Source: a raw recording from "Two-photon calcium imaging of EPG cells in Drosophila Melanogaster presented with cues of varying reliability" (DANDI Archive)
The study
The authors image EPG head-direction (compass) neurons in head-fixed Drosophila walking on an air-supported ball, with a visual stripe and/or wind as direction cues, to ask how cue reliability shapes the head-direction signal and how cues are combined and learned.

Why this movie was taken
It is one of many recordings, a stripe-only closed-loop block (the bright stripe moves with the fly's own turns) before a block pairing stripe and wind. Adult female, fly 38, 60D05/GCaMP7f; GCaMP7f brightens with calcium. The protocerebral bridge runs across the frame; each half maps the full circle of directions. Top: two-photon fluorescence, mean of 12 planes. Bottom: same view, rise above each pixel's 20th percentile in this clip, so leftover brain movement also shows. 183 frames, 0-59.49 s, about 0.33 s apart, each averaging three volumes. Motion-corrected in plane, smoothed, fixed contrast, rotated, possibly mirrored; scale not recorded. Ball heading, not shown in the frames (cumulative degrees): 0 at 0 s, 82 at 3 s, 78-84 until 34.5 s, 90 at 36 s, 130 at 37.5 s, 157 at 42 s, 76 at 46.5 s, then 82-114 to 58.5 s. The excerpt had the most turning of three random stretches.

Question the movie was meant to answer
How does the spatial pattern of EPG calcium activity in the bridge relate over time to the fly's heading when the stripe is the only direction cue?

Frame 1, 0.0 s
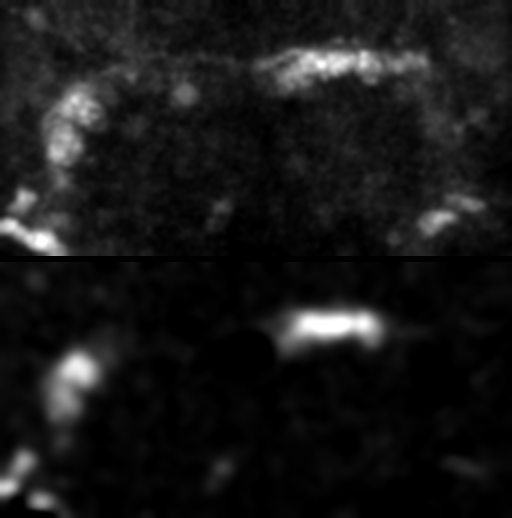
EPG neurons are the fly's compass cells. Each has dendrites in one wedge of the ellipsoid body, a ring outside this view, and sends an axon to one glomerulus of the protocerebral bridge. In other work, local recurrent excitation and broad inhibition, partly through Δ7 neurons in the bridge, let one bump of activity survive on the ring. Turning signals push the bump round through PEN neurons, while visual ring neurons anchor it to landmarks through plastic inhibitory synapses. Because EPG axons divide between the two halves of the bridge, one ring bump should appear there twice.

Here the network holds a single, well-defined heading estimate: GCaMP7f reports raised calcium in a few adjacent glomeruli of each half, while most others stay near baseline. One patch lies laterally in its half and the other toward the midline, as expected if both halves map the circle in the same direction across the brain, so the two probably encode one angle. The bright corner structures lie off the main arc and may not carry compass signal.

The bump's offset from true heading is arbitrary, so one frame cannot test accuracy. The ball record's 82-degree turn by 3 s should show whether both patches shift together.

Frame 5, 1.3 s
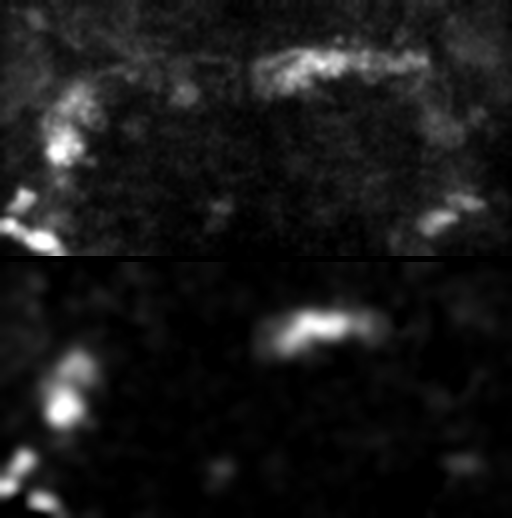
The compass bump has begun to rotate, and both bridge copies move together. For the first 0.7 s, the EPG population holds its starting angle. Activity then passes to neighbouring neurons: in one half, the more lateral glomerulus draws level by 1.0 s and dominates by 1.3 s, while its medial neighbour dims. In the other half, calcium falls at the lateral end of the patch and rises toward the midline. The glomeruli stay in place as their brightness changes, so brain movement is an unlikely cause.

Travel in the same direction across the brain supports the earlier reading that both halves encode one angle. The shift is up to about one glomerulus, nominally 45 degrees, and probably belongs to the 82-degree turn recorded by 3 s. PEN neurons on one side of the bridge are probably more active, exciting the adjacent ring wedge, while the moving stripe may pull the same way. Slow indicator decay could leave some of the old position visible.

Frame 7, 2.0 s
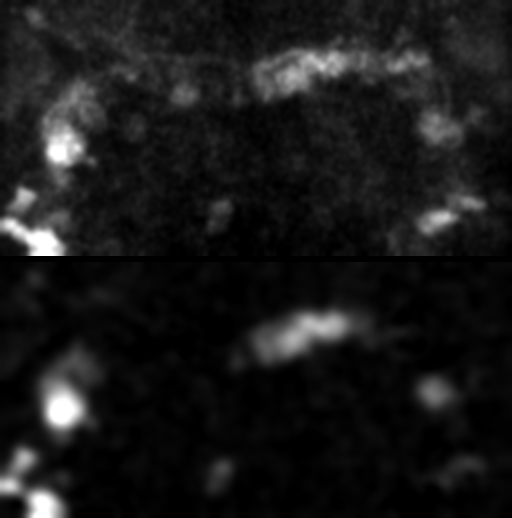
The bump keeps rotating in the same direction, and in both halves of the bridge it now seems to be crossing the edge of the map. In the half with the medial patch, EPG calcium falls at the patch's lateral end and spreads toward the midline. Meanwhile an outer glomerulus of that same half, near baseline at 1.3 s, brightens faintly by 1.6 s and by 2.0 s stands about 50% above its own resting level, with quieter glomeruli between. This is probably one bump, not a competing heading: opposite ends of each half represent neighbouring directions on the ellipsoid-body ring, so a bump leaving one end re-enters at the other.

In the other half, the lateral glomerulus stays dominant while its medial neighbour fades. The glomerulus beside the midline looks faint because it holds little resting GCaMP7f, but it rises about 40% over its own resting level by 2.0 s, in step with the outer glomerulus opposite. This half's wrap is therefore beginning too, as one shared angle predicts. Matched rises at two distant sites favour new activity over brain movement, although an off-arc corner structure brightens too. PEN drive probably still pushes the bump as the fly turns.

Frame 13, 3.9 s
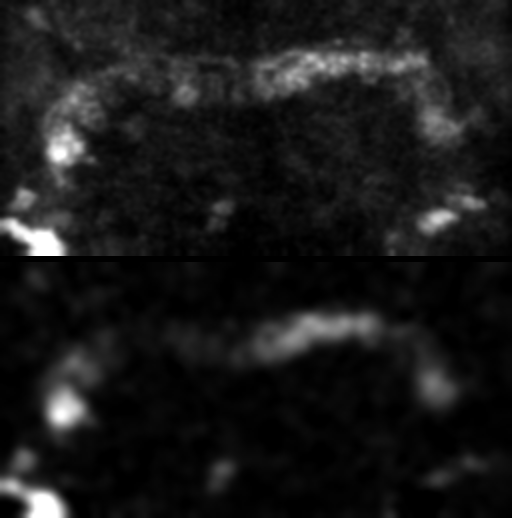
The compass bump has largely stopped travelling and is now becoming weaker and broader. By about 2.3 s the EPG activity has settled: the lateral glomerulus still dominates one half of the bridge, and the other half keeps its medial patch and outer glomerulus. This fits the ball record, which reaches 82 degrees by 3 s and then stays nearly flat. With little turning, PEN drive on the two sides is probably balanced again, and recurrent excitation and the stripe hold the position.

The medial patch regains its lateral end by 2.3 s, a small backward shift or a widening. From 3.3 s, calcium in the outer glomerulus spreads medially, narrowing the quiet gap, while the peaks in both halves dim. The glomeruli beside the midline in the opposite half rise further, matching the outer glomerulus. Spreading on both flanks favours broadening over renewed rotation. In other work, EPG bump amplitude falls with the fly's rotational speed, partly because turn-driven dopamine release wanes (PMC9729112). That fits the dimming as turning stops; weaker certainty is an alternative.

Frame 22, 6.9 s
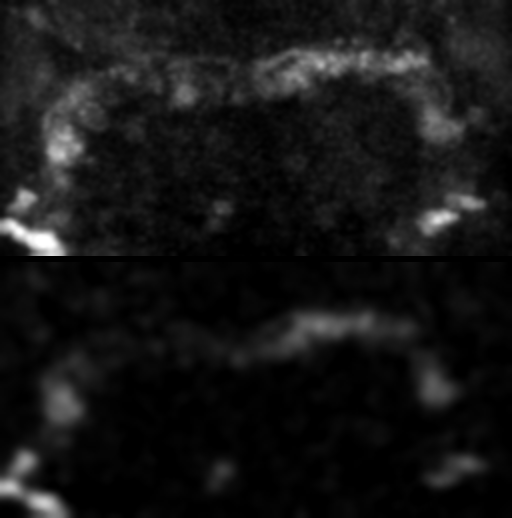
The compass network briefly rebuilds a strong, compact bump, then lets it weaken and broaden again, although the ball record shows almost no turning. By 4.6 s the EPG neurons of the medial patch brighten while that half's outer glomerulus dims. In the opposite half, the dominant lateral glomerulus stays strong, its medial neighbour brightens and the haze beside the midline fades. The weakening at 3.9 s was therefore temporary.

These paired changes fit sharpening plus a drift back toward the starting angle, by nearly one glomerulus by 5.6 s. From 5.2 s the peaks fade in both halves. By 6.5 s the outer glomerulus recovers and the medial neighbour dims, so the drift reverses. At 6.9 s the bump is less than half as strong as at 3.9 s and sits slightly forward of its position then.

The represented angle thus wanders by about one glomerulus while heading stays at 78-84 degrees, which suggests internal drift as the drive falls. Changing walking speed or arousal could alter EPG drive, while weaker stripe-driven inhibition could broaden the bump; neither was measured here. Off-arc structures also change, so slight axial brain movement may contribute.

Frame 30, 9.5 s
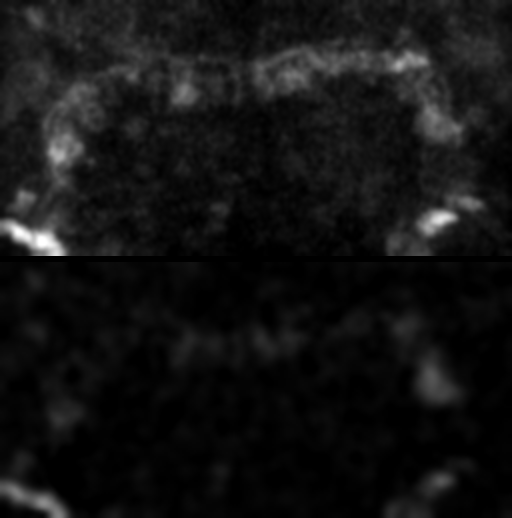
The compass bump weakens steeply and shifts forward across the edge of the map, although the ball record stays at 82-83 degrees. EPG calcium in the medial patch of one half falls, fastest before 7.8 s, leaving only weak, patchy signal by 9.5 s. The dominant lateral glomerulus of the opposite half fades more gradually. Loss in both halves suggests reduced drive to the EPG network. Turning has almost stopped, and in other work bump amplitude falls with rotational speed, partly through less dopamine (PMC9729112). Forward walking and arousal were not measured here.

The outer glomerulus of the medial-patch half is the exception: it peaks at 7.2 s, about 70% above its own resting level, and is still near 50% at 9.5 s. The glomerulus beside the opposite midline does the same, peaking with it at about 70% and remaining near 40%. It looks like faint haze only because its resting fluorescence is about half as bright. The two copies therefore still agree on one weak bump, roughly one and a half to two glomeruli forward of its average position at 3-6 s. With no turn to explain it, internal drift in a weakly driven network is the likeliest cause. Off-arc structures also fade or change shape, but slight axial movement would not readily produce these matched rises.

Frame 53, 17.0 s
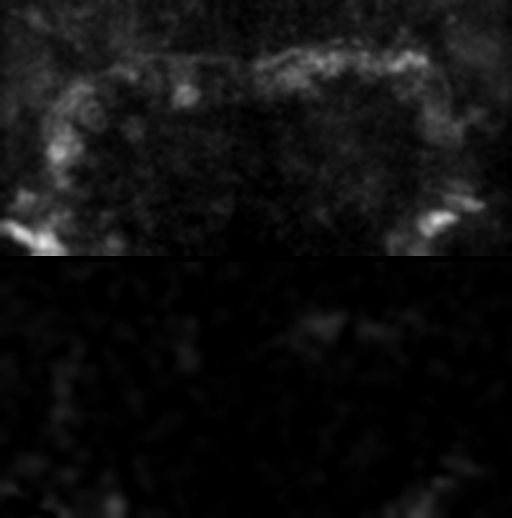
The compass network goes quiet: the weak bump fades away, and the EPG population then shows no readable bump, while the ball record stays within a few degrees. The outer glomerulus and its partner beside the opposite midline decline together, from about 40-50% above rest at 9.5 s to 20-25% by 11.4 s and under 20% by 13.4 s. A faint, broad rise in the medial and middle glomeruli of the outer glomerulus's half at 10.8 s also fails to hold. By 14.4-15.7 s both halves are close to their lowest level in this clip, and the glomeruli still visible mostly show resting GCaMP7f fluorescence.

Because the fade is matched in both copies, the forward-shifted angle seen at 9.5 s stands as the last readable one. Its loss is better explained by falling drive than by the two halves disagreeing. With the fly not turning, loss of locomotor, dopaminergic or arousal drive is the likeliest cause, but none of these was measured; the stripe alone evidently does not sustain a strong bump here. At 17.0 s calcium rises slightly in the middle of one half, with a trace laterally in the other, too weak to call recovery.

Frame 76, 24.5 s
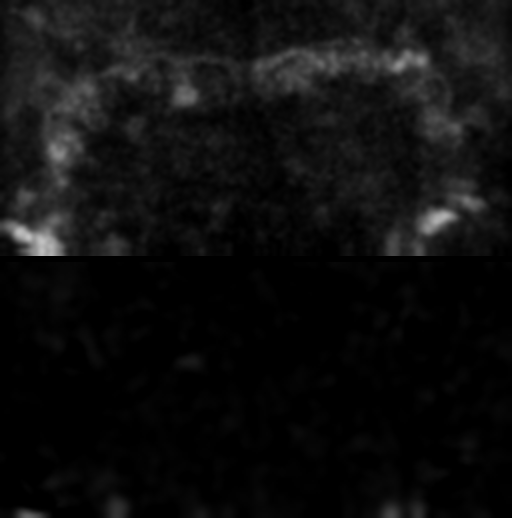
The compass network stays silent: over these 7.5 s the EPG population forms no readable bump, and the ball record shows almost no turning. The slight rise at 17.0 s is gone by 18.3 s, so it was not a recovery. A faint lateral trace in both halves at 19.6 s also vanishes by 20.9 s, and the brief dimming of one half at 18.3 s reverses, more like slight axial movement than signalling.

Recurrent excitation is probably below the level needed to keep a strong bump going, and the stripe alone does not restart it. A still, poorly aroused fly remains the likeliest reason, though neither state was measured. The angle is not necessarily lost: this quiet period probably sets much of the 20th-percentile baseline, so steady weak activity would be subtracted. The still-bright lateral glomerulus could therefore be resting GCaMP7f or a faint persistent bump. The turn after 34.5 s should show whether EPG activity returns.

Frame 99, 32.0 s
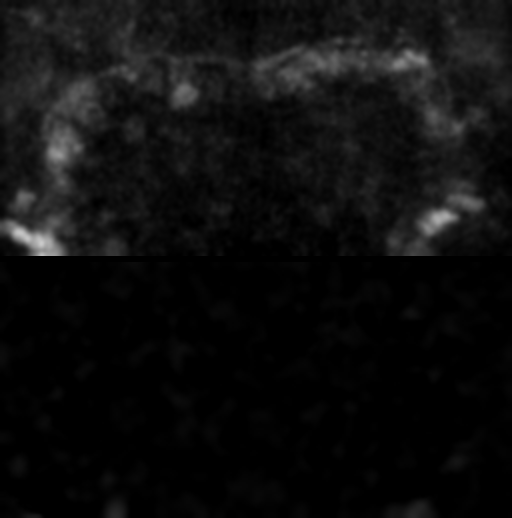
The compass network does not visibly change: from 24.5 to 32.0 s the EPG population stays silent, with no glomerulus in either half of the bridge rising above flicker, while the ball record remains nearly flat. The only rises above baseline that persist lie off the arc, at the edge of the view, and do not look like compass signal.

The quiet state has now lasted about 17 s, far longer than GCaMP7f takes to decay, so the fluorescence still outlining the bridge is not leftover calcium from the earlier bump. Its uneven pattern, including the brighter lateral glomerulus, barely varies, which fits differences in indicator level or neurite density between glomeruli, though steady weak firing is not excluded.

A silence this stable suggests that EPG neurons are missing a sustained drive, probably tied to walking or arousal, rather than being briefly suppressed. The stripe's presence alone still does not bring back a strong bump.

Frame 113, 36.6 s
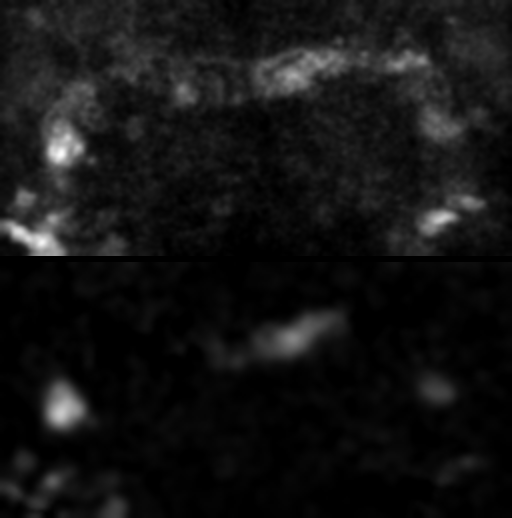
The compass network switches back on, and its bump returns near the angle held at 3-6 s rather than the forward-shifted angle of the weak bump at 7-12 s. A weak rise appears at 33.0-33.7 s in the lateral glomerulus of one half and the medial patch of the other, and lingers faintly to 36.0 s. Within the next 0.6 s, EPG calcium rises sharply at both sites. The outer glomerulus of the medial-patch half lights more weakly, with a partner beside the midline opposite, supporting one bump straddling the edge of the map.

The ball record is flat at 80 degrees until 34.5 s, reads 90 at 36 s and climbs to 130 by 37.5 s. The strong return thus coincides with the start of a turn, which fits movement- or arousal-related drive lifting recurrent excitation above threshold. The weak rise precedes any recorded turn and may reflect brief arousal or walking without turning.

It sits within about half a glomerulus of the 3-6 s position, so the network did not simply resume the last angle it showed. That favours stripe-tuned inhibition placing the bump anew over plain storage, but the signals at 7-12 s and 33-36 s are both weak.

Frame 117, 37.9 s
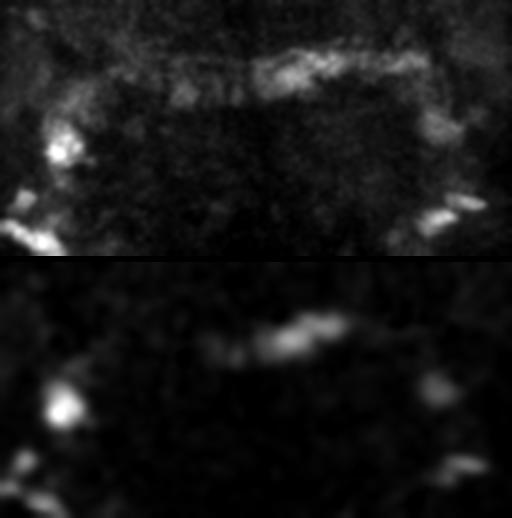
The compass bump makes a partial step in the direction of the first turn, then swings back. By 36.9 s, calcium rises in the outer glomerulus of the half with the medial patch and in its partner beside the opposite midline, while the medial patch loses its lateral end. This pairing strengthens the reading of one bump wrapping round the map. The dominant lateral glomerulus opposite stays bright throughout, and the step is about half a glomerulus.

The step fits the 40-degree ball turn between 36 and 37.5 s, probably driven by asymmetric PEN input. From 37.6 s the wrap pair fades, and by 37.9 s the medial patch's lateral end brightens strongly, with a faint medial spread opposite, a return of nearly one glomerulus. Off-arc structures do not follow this reversal, arguing against brain movement.

The ball record reads 130 degrees at 37.5 s and 127 at 39.0 s, so it shows almost no net return turn. Either the fly turned back and forth between those samples, or the bump slipped, perhaps pulled by stripe-tuned inhibition. The slip is the simpler reading.

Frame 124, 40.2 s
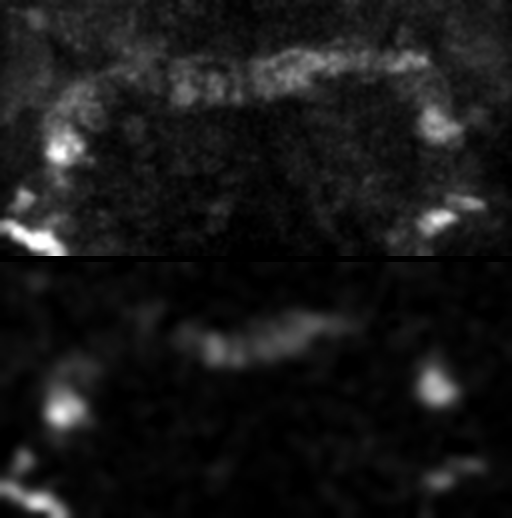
The compass bump keeps to its set-back position for about two seconds, wavering by roughly half a glomerulus, then jumps forward again. At 39.6-39.9 s it leans further back: the medial patch extends laterally, the outer glomerulus of the same half dims, and activity strengthens medial to the dominant lateral glomerulus opposite.

By 40.2 s that outer glomerulus brightens sharply together with its partner beside the opposite midline, while the medial patch and the medial neighbour opposite fade. The bump moves about 60 degrees in that one frame (0.33 s), so the step probably reflects a quick turn with asymmetric PEN drive. The ball record agrees in direction and time, reading 127 degrees at 39.0 s and 156 at 40.5 s, although the bump moves further than the fly. Residual calcium at the old site may partly explain the broad profile.

The two-second stay makes the earlier swing back more than a momentary fluctuation. Because heading at 39.0 s is still 127 degrees, a lagging or slipped bump that then catches up explains it better than a lasting return turn. Off-arc structures shift slightly, but brain movement would not readily produce these matched changes.

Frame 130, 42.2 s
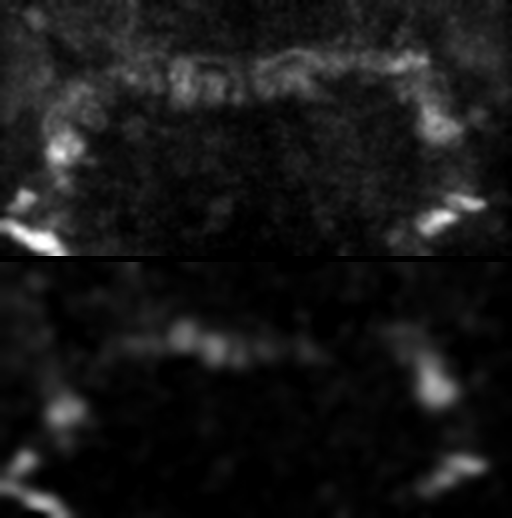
The compass bump completes its forward jump by 40.5 s, then creeps on by only about half a glomerulus, with most of it now across the edge of the map. In the half with the medial patch, that patch loses its lateral end by 40.5 s and fades to a trace by 42.2 s. The same half's outer glomerulus peaks at 40.5 s and becomes the brightest on the arc, then dims as activity spreads to its medial neighbour from about 41.2 s. The opposite half matches this: its lateral glomerulus dims steadily, while activity beside the midline spreads outward to the next glomerulus, which gains about half its own resting level by 41.8 s.

The ball record explains the change of pace: heading is 156 degrees at 40.5 s and 157 at 42 s, so the fly had nearly stopped turning. PEN drive probably carried the jump, but sustained asymmetric drive is not needed for the creep. The bump may be settling toward an angle the turn had already set, with GCaMP7f fading at the sites it left, or drifting as it weakens. An off-arc structure also brightens, but brain movement would not readily produce matched handovers in both halves.

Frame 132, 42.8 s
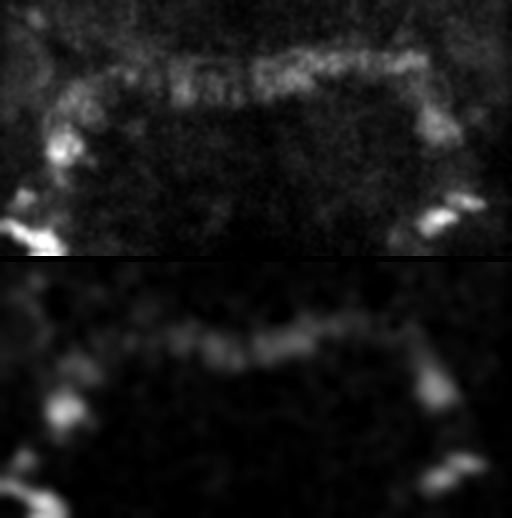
The compass bump stops its forward rotation and begins to swing back across the edge of the map, and both bridge copies show it. At 42.5 s, the glomeruli beside the midline that had just taken over begin to dim, and a faint signal returns in the medial patch of the opposite half. By 42.8 s that patch has refilled and spreads laterally, while its half's outer glomerulus weakens. In the other half, the lateral glomerulus brightens and its medial neighbour lights faintly, as expected for the same backward shift.

This reversal has support from the ball record, which falls from 157 degrees at 42 s to 76 by 46.5 s, so the fly is probably starting its return turn. The PEN imbalance has probably flipped, with the stripe pulling the same way. The broad, low profile away from the lateral glomerulus may mix new activity with decaying GCaMP7f signal. Off-arc structures also change shape, so slight brain movement may contribute, but it would not easily explain the matched shift.

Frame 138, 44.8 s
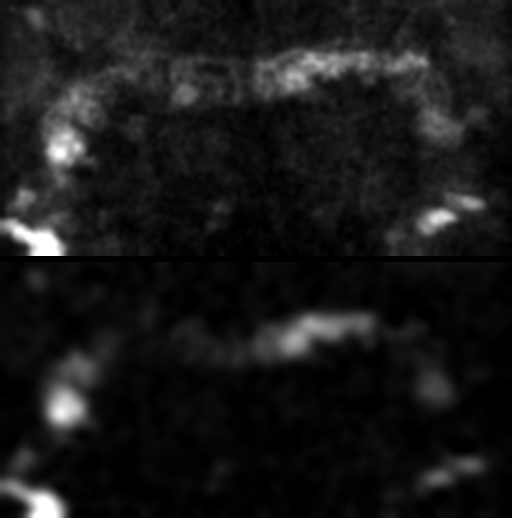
The compass bump completes its swing back, with most of its activity again on the starting side of the map's edge. In the half with the medial patch, EPG calcium rises there from 43.1 s and spreads laterally in steps, reaching furthest at 44.8 s, while that half's outer glomerulus dims until about 44 s and then lingers weakly. The opposite half agrees: the signal beside the midline loses much of its strength by 44 s but also lingers, the lateral glomerulus strengthens, and its medial neighbour gains mainly at 44.5-44.8 s.

This backward travel, a little over one glomerulus, runs alongside the recorded return: 157 degrees at 42 s, 120 at 43.5 s and 106 at 45 s. That makes the return-turn reading firm. Reversed PEN asymmetry probably carries the bump, with the stripe pulling the same way. As one site gains, broad inhibition, partly through Δ7 neurons, probably suppresses the old one. The lingering signal at both wrap sites could be slow GCaMP7f decay or the bump's remaining flank.

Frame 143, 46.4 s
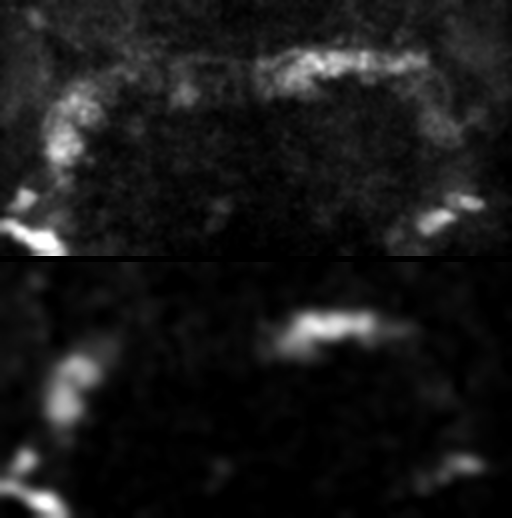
The compass bump rotates further back and then tightens, leaving the edge of the map. In the half with the medial patch, EPG calcium in the outer glomerulus fades from 45.4 s and is almost gone by 46.4 s. The patch's strongest activity moves laterally, then brightens sharply in the last 0.3 s. In the opposite half, the lateral glomerulus dims while its medial neighbour rises past it, and most of the haze beside the midline disappears.

These matched handovers fit the end of the recorded return turn, 106 degrees at 45 s to 76 at 46.5 s, probably with PEN input still biased backward. The late brightening with a quieter surround suggests recurrent excitation and broad inhibition are sharpening the bump.

At similar headings near 2-4 s the lateral glomerulus dominated, so the bump now sits nearly one glomerulus further back, close to where it was at 0 s. The 6-degree difference in recorded heading is too small to explain that, and slow GCaMP7f decay would hold the bump forward instead. A slip in offset, or an overshoot by the bump, is therefore more likely.

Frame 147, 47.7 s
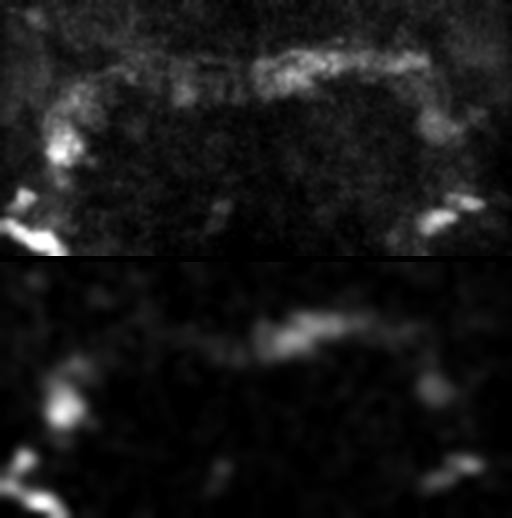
The compass bump stops its backward drift and swings forward toward the edge of the map, again in both bridge copies. At 46.7-47.1 s, EPG activity still reaches slightly further back: a weak flank extends laterally from the medial patch and medially in the opposite half. From 47.4 s the bump moves forward. The medial patch loses its lateral end and shifts toward the midline, while its half's outer glomerulus, a trace at 47.1 s, brightens steadily. Opposite, the lateral glomerulus strengthens as its medial neighbour fades, and faint haze returns beside the midline.

The ball record rises from 76 degrees at 46.5 s to 99 at 48 s, so a real forward turn drives this, and PEN asymmetry has probably flipped again. The bump moves by more than one glomerulus for a turn of about 23 degrees. It ends slightly forward of its 2-4 s position, as expected for a heading somewhat above 82. The backward excess at 46.4 s was therefore brief, more like an overshoot by the bump than a lasting slip of its offset.

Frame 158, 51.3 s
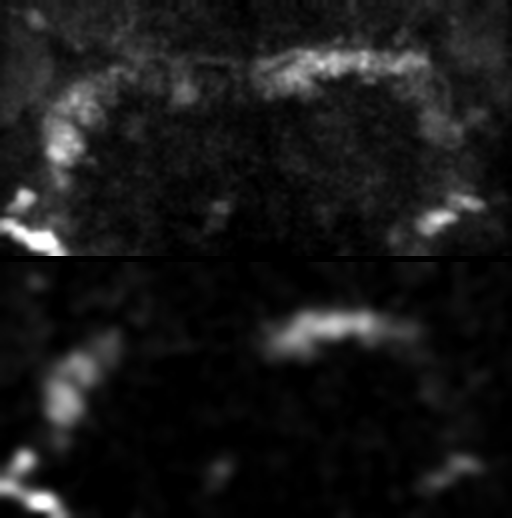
The compass bump makes a slow backward drift away from the edge of the map, matched in both bridge copies. EPG activity first strengthens at its existing position, with the lateral glomerulus of one half peaking at 48.4 s. That glomerulus then dims over about 3 s while its medial neighbour rises to match it, and by 51.3 s a third, still more medial glomerulus joins faintly. In the opposite half, the patch extends laterally as its midline end weakens, and the outer glomerulus fades almost to baseline.

The ball record drifts back over the same seconds, 99 degrees at 48 s, 85 at 49.5 s and 82 at 51 s. A gentle return turn with a mild PEN imbalance therefore explains the direction and the slow pace. It does not explain the size: the bump travels more than one glomerulus for a turn of about 17 degrees, and ends nearly one glomerulus further back than at 2-4 s, at the same recorded heading of 82. A slip in offset, which I thought brief at 47.7 s, is therefore plausible again, perhaps with a gentle pull from stripe-tuned inhibition. The off-arc structures barely change, arguing against brain movement.

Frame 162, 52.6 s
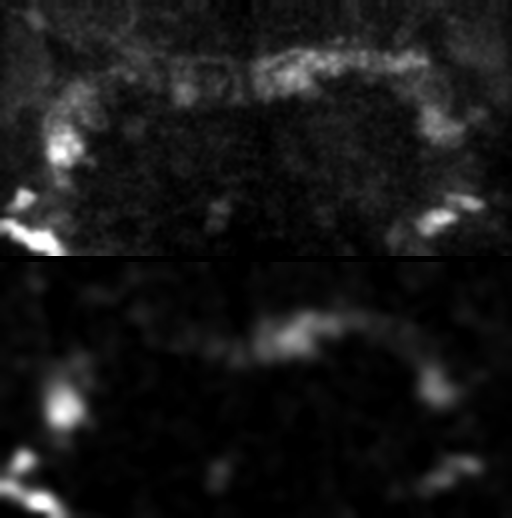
The compass bump reverses its slow drift and rotates forward past the edge of the map within about 1.3 s, in both bridge copies. The leading side moves first: in the half with the medial patch, the outer glomerulus rises faintly at 51.6-52.0 s and clearly by 52.3-52.6 s, while the patch's lateral end fades mainly from 52.3 s. Opposite, the third glomerulus and then the medial neighbour dim, the lateral glomerulus brightens strongly, and the glomeruli beside the midline rise by 52.6 s.

The lag at the trailing side fits slow GCaMP7f decay, though suppression following the new activity could add to it. The ball record turns forward at the same time, from 82 degrees at 51 s to 99 at 52.5 s, so PEN asymmetry has probably flipped again. The bump nevertheless moves about 75 degrees for a turn of about 17, so the stripe may also be correcting a bump that had slipped back. It now sits somewhat forward of its 2-4 s position, in keeping with the larger heading, so the slip raised at 51.3 s did not last.

